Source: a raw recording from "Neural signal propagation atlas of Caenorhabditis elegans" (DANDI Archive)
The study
The authors activate single head neurons of immobilized, awake C. elegans with a cell-sized two-photon spot, about every 30 s, while imaging calcium across the head, to measure how activity propagates between neurons and compare it with the anatomical wiring.

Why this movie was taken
It is a 59 s excerpt of one recording among 113 wild-type-background animals (here AML462, L4 larva, worm 37), not chosen for its content. Neurons express nuclear GCaMP6s (brighter = more calcium) and the light-activated actuator GUR-3/PRDX-2. Left: fluorescence; small spots are neuronal nuclei, much larger blobs probably are not neurons. Right: change from the first 7 s, orange up, blue down, saturating at ±100%, each frame averaged with the previous one. Each frame is a maximum projection of about 25 planes, 2 volumes/s, so depth is lost. No motion or bleaching correction; movement gives paired orange and blue edges. Scale not recorded. Pulses: RIAR, 7.5–8.0 s (ring 47% from left, 60% from top of each panel); an unidentified neuron, 38.3–38.8 s (50%, 82%). The ring marks the aim from 3 s before a pulse and is red during it; a flash only during a pulse may be laser artefact.

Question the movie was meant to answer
Does calcium change in the targeted neuron or in other neurons around each pulse, and if so where, when and in which direction?

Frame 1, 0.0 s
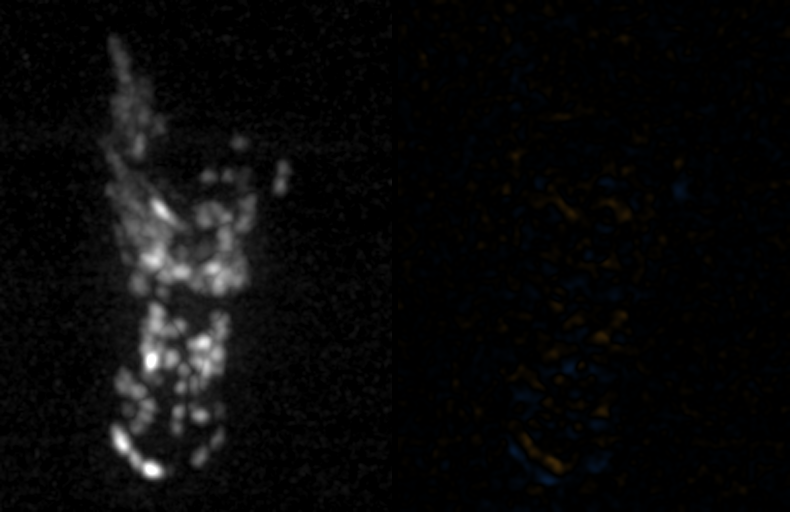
The head nervous system of an immobilized, awake L4 worm is at baseline, about seven and a half seconds before its first stimulus. Its neuron cell bodies crowd into ganglia around the pharynx and exchange signals in the nerve ring through chemical synapses and gap junctions, and also by released neuropeptides. In other work, many C. elegans neurons use graded potentials, with depolarization opening voltage-gated calcium channels. Nuclear GCaMP6s reports the slower calcium rise that reaches the nucleus, so each neuron appears as a spot, while the neurites that carry the signals stay unseen. The larger, diffuse bodies at one end of the head are probably not neurons.

The experiment will excite RIAR, an interneuron known to link sensory pathways with head motor neurons, by activating GUR-3/PRDX-2, then ask which partners gain or lose calcium. Resting brightness differs widely between nuclei, but one frame cannot separate calcium from reporter expression or overlap in depth.

No neuron stands out as strongly active: departures from the early average are faint and scattered. Paired gains and losses along the bright arc of bodies at the other end suggest slight tissue movement. Because this frame belongs to the reference period, small differences are expected, and ongoing spontaneous activity cannot be excluded.

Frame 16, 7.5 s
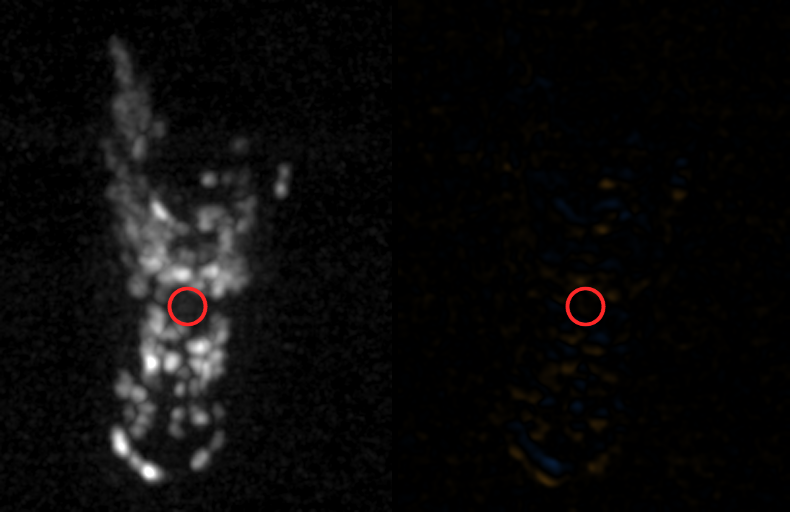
RIAR's pulse is just starting, and neither RIAR nor any other neuron yet shows a clear calcium change. Nuclear GCaMP6s stays dim at the target, which lies in a nucleus-poor gap between two ganglion clusters, probably where nerve-ring neuropil crosses. Silence this early is not failure: light acting through GUR-3/PRDX-2 must first depolarize the cell, calcium must rise and spread into the nucleus, and GCaMP6s must then respond. Averaging with the preceding frame further dilutes an onset.

The network looks quiet before the pulse, although these frames belong to the reference period, so only a large change would stand out. One nucleus in the cluster beyond the gap brightens and dims repeatedly, but nuclei far away, at other depths of the projection, flicker in step with it within single volumes. That shared rhythm points to how each depth sweep happens to cut the nuclei rather than to neural activity, so brief blinks should not be read as calcium. The fine gain-and-loss pairs now seen across the head, with the terminal arc's edges reversed from the first frame, fit a slow tissue drift. It was already under way before the pulse, so nothing ties it to the stimulus.

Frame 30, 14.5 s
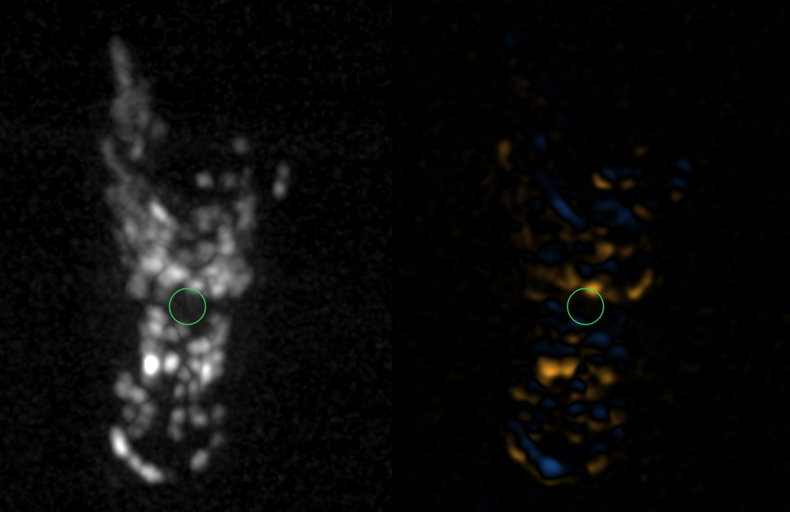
Three neurons near RIAR's target are gaining calcium, and the clearest lies at the target's own rim. This neuron, on the border of the ganglion facing the gap, begins to brighten at about 12 s and has roughly doubled by 13 to 14.5 s. Its gain fills one compact nucleus and survives when the nucleus is followed through the drift, so GCaMP6s is reporting real calcium entry rather than a sliding edge. Two neighbouring neurons in the cluster across the gap rise over the same seconds. One gains about 40 percent; the other is too bright in the display for its size to be judged.

The centre of RIAR's target stays dark, apart from a faint glow during the pulse itself. RIAR could still have responded, because RIA is known to confine much of its calcium to compartments of its axon (PMC6325537), where a nuclear reporter would miss it.

These rises start about four seconds after the pulse. Slow drive of a displaced RIAR or of a neighbour touched by the laser could take that long, as could a relay through several neurons or neuropeptides. Spontaneous activity fits as well, and one trial cannot tell.

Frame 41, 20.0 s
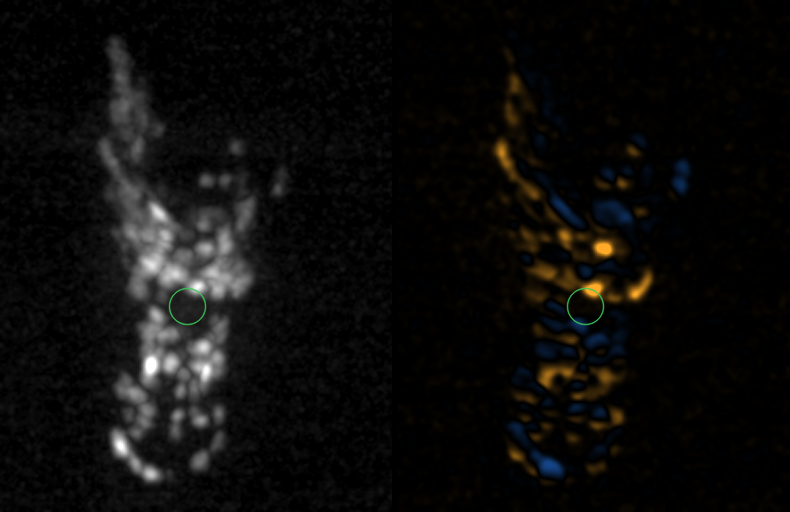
Another neuron, deeper inside the ganglion that borders the gap, is now gaining calcium while the earlier pair relaxes. This inner neuron starts to brighten at about 14 s and reaches roughly three times its early level by 19 to 20 s. It fills a compact nucleus and keeps its gain when the drift is followed, so calcium entry is much likelier than an edge shift. The neuron at the target's rim has climbed further, to about two and a half times its early level. It could be a displaced RIAR or a neighbour; the target's centre remains dark. The pair's gain has shrunk and broken up by 20 s, probably as calcium is pumped out and GCaMP6s slowly releases it.

Some nuclei go the other way. From about 13 s an isolated pair outside the large ganglion and a bright nucleus of the terminal arc each lose about two fifths of their fluorescence. That is too fast and too local for bleaching; falling calcium is possible, but slipping out of the imaged depth is at least as likely because the tissue is drifting.

The inner neuron's rise, starting about six seconds after the pulse, could be slow, indirect signalling or spontaneous activity.

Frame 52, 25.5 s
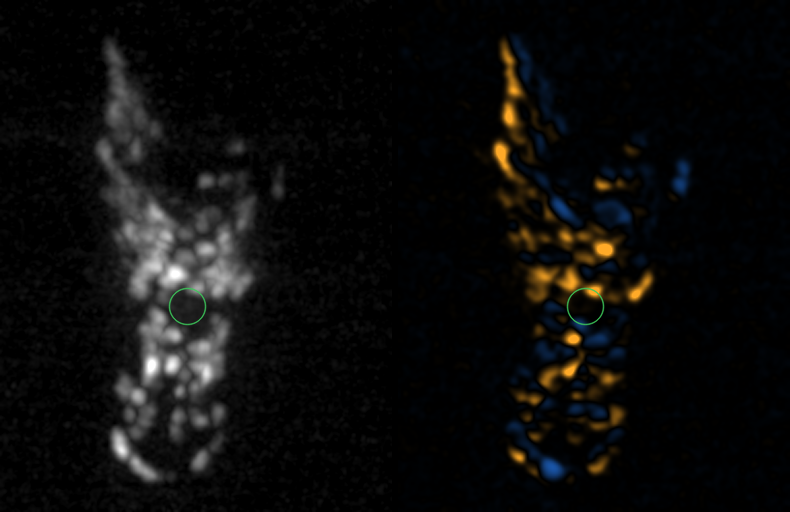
The inner neuron is holding its calcium high, while the neuron at the target's rim has begun to recover. The inner neuron peaks near three and a half times its early level at about 22 s and stays above three times at 25.5 s, so channel-driven calcium entry is probably almost balancing clearance, as a sustained graded depolarization would allow. The rim neuron stayed bright until about 23.5 s and has since lost roughly half of its gain, as expected once its drive weakens and pumps clear calcium. Neighbouring nuclei in the ganglion blink in single volumes, but in step with distant cells, so no second neuron can be said to take over.

Across the gap, another nucleus near the target gains from about 22 s and is some 40 to 45 percent above its early level by 25.5 s. Its compact gain suggests calcium entry, although neighbouring losses leave room for movement. The isolated pair outside the large ganglion has meanwhile sunk to about 40 percent of its early fluorescence.

RIAR's target centre remains dark, and the elongated body's stronger paired flanks show that drift is growing. A gain starting some 14 s after the pulse looks more like ongoing spontaneous activity or movement than a direct RIAR effect, though slow peptide signalling remains possible.

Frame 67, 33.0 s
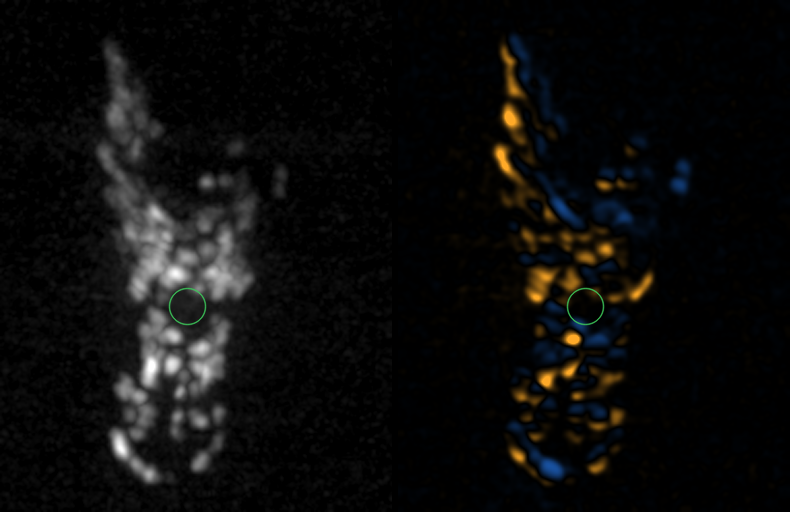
The inner neuron is now recovering after a sustained calcium rise of roughly ten seconds. It stayed about three times its early level until 29 to 29.5 s, then lost about half of its gain by 33 s, also dimming in the raw fluorescence. Its input or intrinsic depolarization has probably weakened, letting pumps clear calcium while GCaMP6s slowly unbinds it. The neuron at the target's rim has finished: it is back at its early brightness by about 31.5 s, completing a single transient of some 20 s.

Across the gap, the neuron near the target keeps its gain, now about 60 percent, to 33 s. Farther into that cluster, a compact gain strengthens from 29 s and is still present at 33 s, but it lies at one end of a bright nucleus, so displacement or overlap could explain it as well as calcium.

The broad paired gains and losses persist, suggesting the tissue has settled in a displaced position. RIAR's target centre remains dark. The neurons rose and fell at different times, so a shared response to RIAR's pulse is not evident; a relay with different delays and ongoing activity both remain open.

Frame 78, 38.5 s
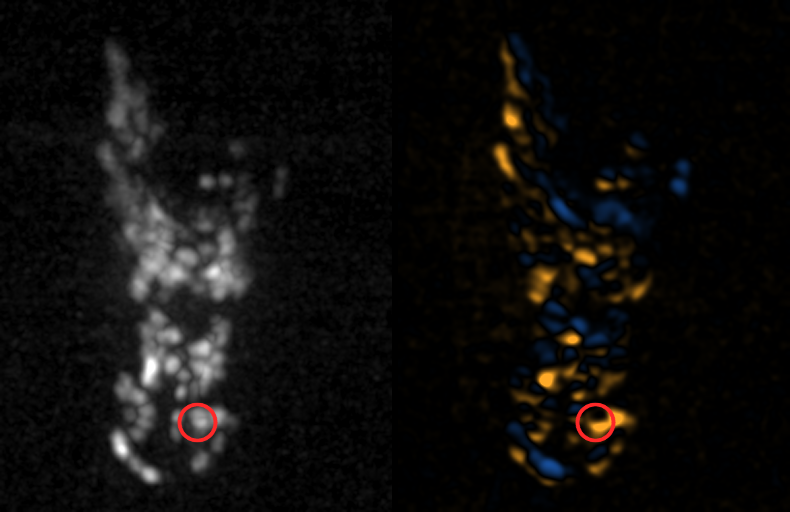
The second stimulus is now reaching its target, an unidentified neuron in the end cluster beside the bright arc, but a calcium response cannot yet be claimed. Fluorescence jumps at the target to about 1.7 times its level just before, and spreads past its nucleus toward the head's outer edge. An abrupt gain during the pulse, wider than one nucleus, fits laser light or excited autofluorescence at least as well as GUR-3/PRDX-2 driving calcium entry. Only a gain that outlasts the pulse would separate them. Unlike RIAR's, this aim point holds a visible nucleus, so a direct response should be easier to see. Its gain on one side and loss on the other were already present before the pulse, which fits the displaced tissue.

Elsewhere the neurons were already changing before the pulse. The inner neuron keeps clearing calcium and is below twice its early level. A nucleus beside it, which had been brightening slowly, reached about twice its early level by 35 s and holds it, although so gradual a rise could partly be drift or overlap. The neuron across the gap stays elevated. None of these changes is an effect of the second pulse.

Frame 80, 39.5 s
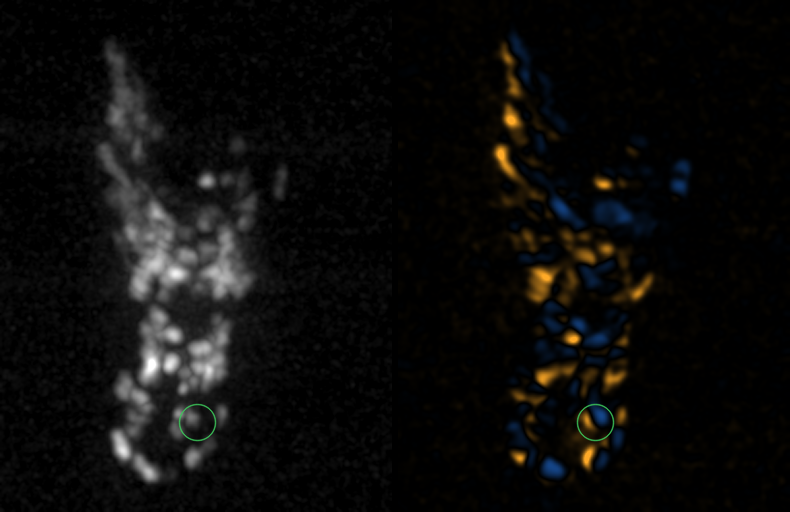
The targeted neuron shows no lasting calcium rise so far. Its flash ended with the pulse: at 39.0 and 39.5 s the nucleus is only a little over half as bright as before the pulse, and the gain seen at 39.0 s was mostly averaging with the pulse frame. Nuclear GCaMP6s normally takes seconds to release calcium, so a loss this fast points to laser light or excited autofluorescence. A slower response could still follow, since calcium must accumulate and reach the nucleus.

The tissue around the target has moved as well, starting in the first volume after the flash. The target and its neighbour nearer the tip slide inward by about half a nuclear width, while the bright arc hardly moves. The movement is therefore local to the target's side rather than a shift of the whole end of the head, and a change of depth probably explains why the target dims. A small muscle twitch or a direct mechanical effect of the light could do this; one trial cannot say which.

One neuron may be joining in. An isolated cell beyond the large ganglion, on the far side of the gap, is already about half again brighter at 39.5 s than just before, outside its earlier range. The neuron across the gap keeps its earlier gain.

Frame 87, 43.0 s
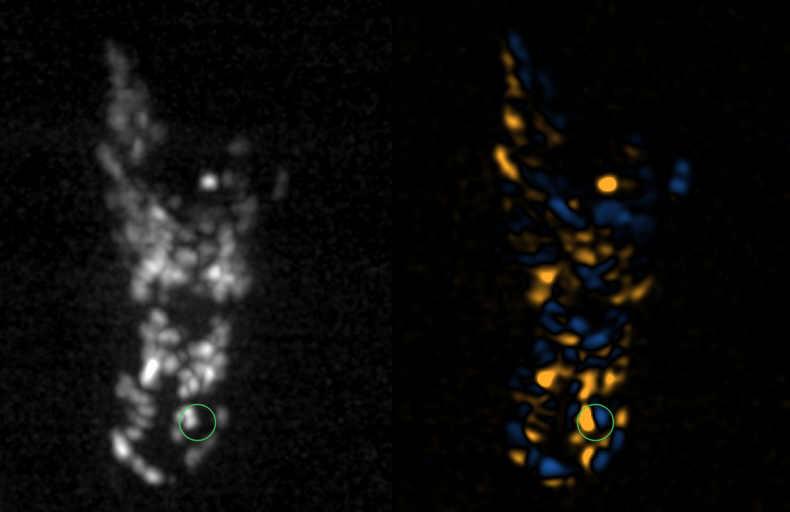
Several neurons are now gaining calcium within about four seconds of the second pulse, but the targeted neuron itself adds little. The strongest is the isolated neuron beyond the large ganglion on the far side of the gap: it more than doubles by 40 s and reaches over three times its early level by 43 s, filling a compact nucleus without a matching loss. A neuron at the edge of the ganglion facing the target begins to brighten at about 40.5 s and has doubled by 43 s.

Within the target's ring the bright patch is two nuclei. The targeted nucleus recovers from its dip by 40.5 s and then stays only about a fifth above its level before the pulse, a small rise that the local displacement could explain. The continuing climb comes from a second nucleus beside it, on the side toward the gap, which was very faint before, appears from about 40 s and is as bright as the target by 42 s. It is probably a neighbouring neuron taking up calcium, perhaps touched by the laser, although a nucleus carried into the imaged depth would look similar.

The isolated neuron leads the target's small rise, so a simple relay from the target is not shown. Nuclear lags can scramble the apparent order, and coincident spontaneous activity remains possible.

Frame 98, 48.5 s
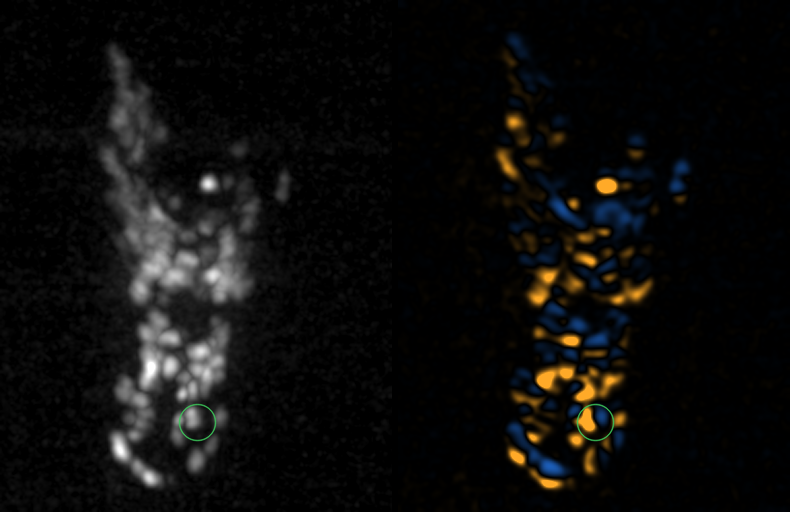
The activity that followed the second pulse is at its height and starting to sort into different time courses. The neuron at the ganglion edge facing the target keeps rising to about 2.4 times its early level near 46 s and is only slightly lower at 48.5 s, so its depolarization outlasted the pulse by many seconds. A rise that began about two seconds after the pulse is compatible with direct or indirect effects of the stimulus, but one trial cannot exclude spontaneous activity. The nucleus beside the elongated bright body also looks brighter in some volumes, but it blinks in step with distant cells and gains little on average.

The targeted nucleus is back near its level before the pulse from about 44 s, while the neighbouring nucleus that appeared beside it stays bright. Much of the saturated gain in the target's ring therefore belongs to that neighbour and to the inward displacement, which persists.

The isolated neuron beyond the gap still holds about three times its early level, suggesting sustained depolarization rather than a brief pulse of input. At 48.5 s, the terminal arc's paired edges strengthen as gains at the opposite end weaken, fitting renewed slow drift of the tissue.

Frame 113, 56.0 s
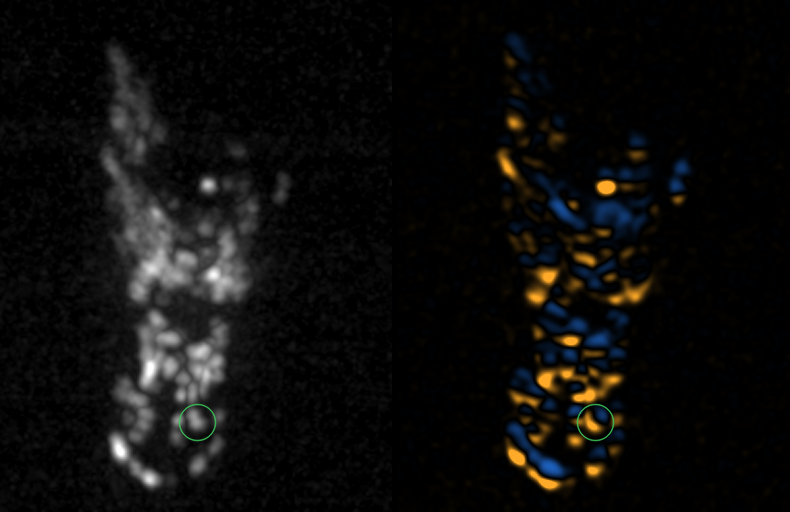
The neurons that became active around the second pulse are now mostly recovering, and no new neuron convincingly joins them. The isolated neuron beyond the gap, brightest at about 43 to 44 s, declines slowly from about 3.1 times its early level at 48.5 s to about 2.7 times at 56 s. Its depolarization has probably weakened, so pumps now remove calcium slightly faster than channels admit it; the saturated change display hides this decline. The neuron at the ganglion edge falls faster, from about 2.2 to 1.7 times its early level.

The target's gain has narrowed from a patch to a crescent by 52 s, with a loss still on the opposite side. This narrowing follows the neighbouring nucleus in the ring, which fades to about half its peak, and the tissue, which slides back toward its place before the pulse. The targeted nucleus itself stays near its earlier brightness.

This overlapping decline suits a transient bout of activity following stimulation, but each nucleus clears calcium at its own pace, so it does not establish a connection. With one trial and ongoing movement, a direct response of the target is only possible, and so is propagation.

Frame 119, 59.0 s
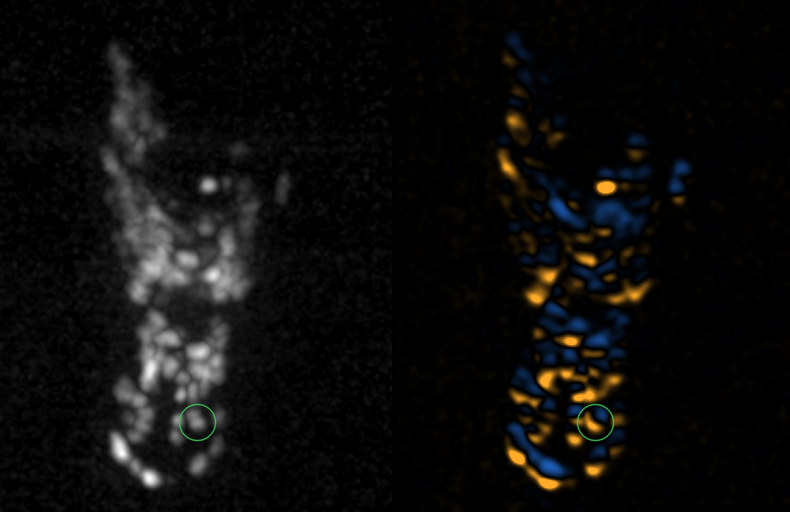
The head network has settled, and no neuron starts a convincing new calcium response before the excerpt ends. The target's crescent of gain thickens slightly at 56.5 to 57 s, then thins again by 57.5 s. So brief a change, with the paired loss persisting, is better explained by a small shift or by how the depth sweep cuts the nucleus than by renewed calcium entry.

The isolated neuron beyond the gap still holds GCaMP6s at about 2.4 times its early level, about 20 s after the second pulse. Continued weak depolarization or slow calcium clearance could sustain this. The neuron at the ganglion edge has fallen to about one and a half times its early level, consistent with continued recovery. The inner neuron, active after RIAR's pulse, is only about 30 percent above where it began.

The remaining gain-and-loss pairs barely change, so the tissue is resting in a displaced position rather than still moving much. Repeated pulses to the same neuron, with motion correction, would be needed to tell propagation from coincident spontaneous activity.

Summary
Head neurons exchange signals through synapses, gap junctions and neuropeptides. Depolarization admits calcium, which nuclear GCaMP6s reports after a delay. No clear change precedes RIAR's pulse at 7.5 s, and RIAR's dark target then showed no lasting response. From about 12 s a neuron at the target's rim rose to about 2.5 times its early level, fell from 23.5 s and was back by about 31.5 s. Two neurons across the gap probably gained calcium over 12 to 14.5 s. An inner neuron of the ganglion bordering the gap rose from about 14 s, peaked near 3.5 times at 22 s, stayed high to 29 s and then declined slowly.

The second pulse, at 38.3 s, gave a brief flash, probably optical. The tissue around the target then slid inward by half a nuclear width. The targeted nucleus dimmed, recovered by 40.5 s and stood only about a fifth above its earlier level until about 43.5 s; a second, previously faint nucleus beside it brightened much more. An isolated neuron beyond the large ganglion rose from 39.5 s to over three times its early level, and a neuron at the ganglion edge facing the target rose from 40.5 s to 2.4 times. Both then declined slowly but stayed elevated to the end.

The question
The movie answers partly. Several neurons gain calcium after each pulse, but neither a direct response nor propagation is established. In other animals of this dataset, targets such as ADER, M4 and AIMR brightened two to four seconds after their pulses and kept rising for many seconds. Neither target here does that convincingly. RIAR's centre stays dark; the rim neuron, starting about four seconds after the pulse, could be a displaced RIAR, a neighbour touched by the laser or a relay. The flash at 38.5 s cannot be counted as calcium, and the second target's small later rise is confounded by movement. The clearest change is the isolated neuron's increase, beginning within a second or so of the second pulse, before the target's own small rise. Decreases also occur from about 13 s, but none is clearly pulse-locked.

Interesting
1. The isolated neuron brightens while its close neighbour stays dim, and it is still about 2.4 times its early level 20 s after the pulse. This could reflect persistent depolarization or slow peptide input. I am fairly sure of the increase, unsure of its cause. Identify the cell, repeat the pulse among sham trials, and compare *unc-31* mutants, which have impaired dense-core vesicle release.

2. An isolated pair at the outer side of the large ganglion falls to about 40 percent of its early fluorescence between 13 and 25 s, and a bright nucleus of the terminal arc to about half by 30 s. Bleaching is unlikely, because average tissue brightness hardly changes over those seconds. Lasting inhibition is possible, but movement in depth is at least as likely. A calcium-insensitive nuclear marker with three-dimensional tracking would decide.

3. After the second pulse the target and its tip-side neighbour slide inward while the bright arc hardly moves, and they have largely returned by 59 s. This could be a local light-evoked contraction, a direct effect of the laser or a chance twitch; confidence in the cause is low. Test with repeated pulses, off-target pulses and animals lacking GUR-3/PRDX-2, while imaging muscle calcium.

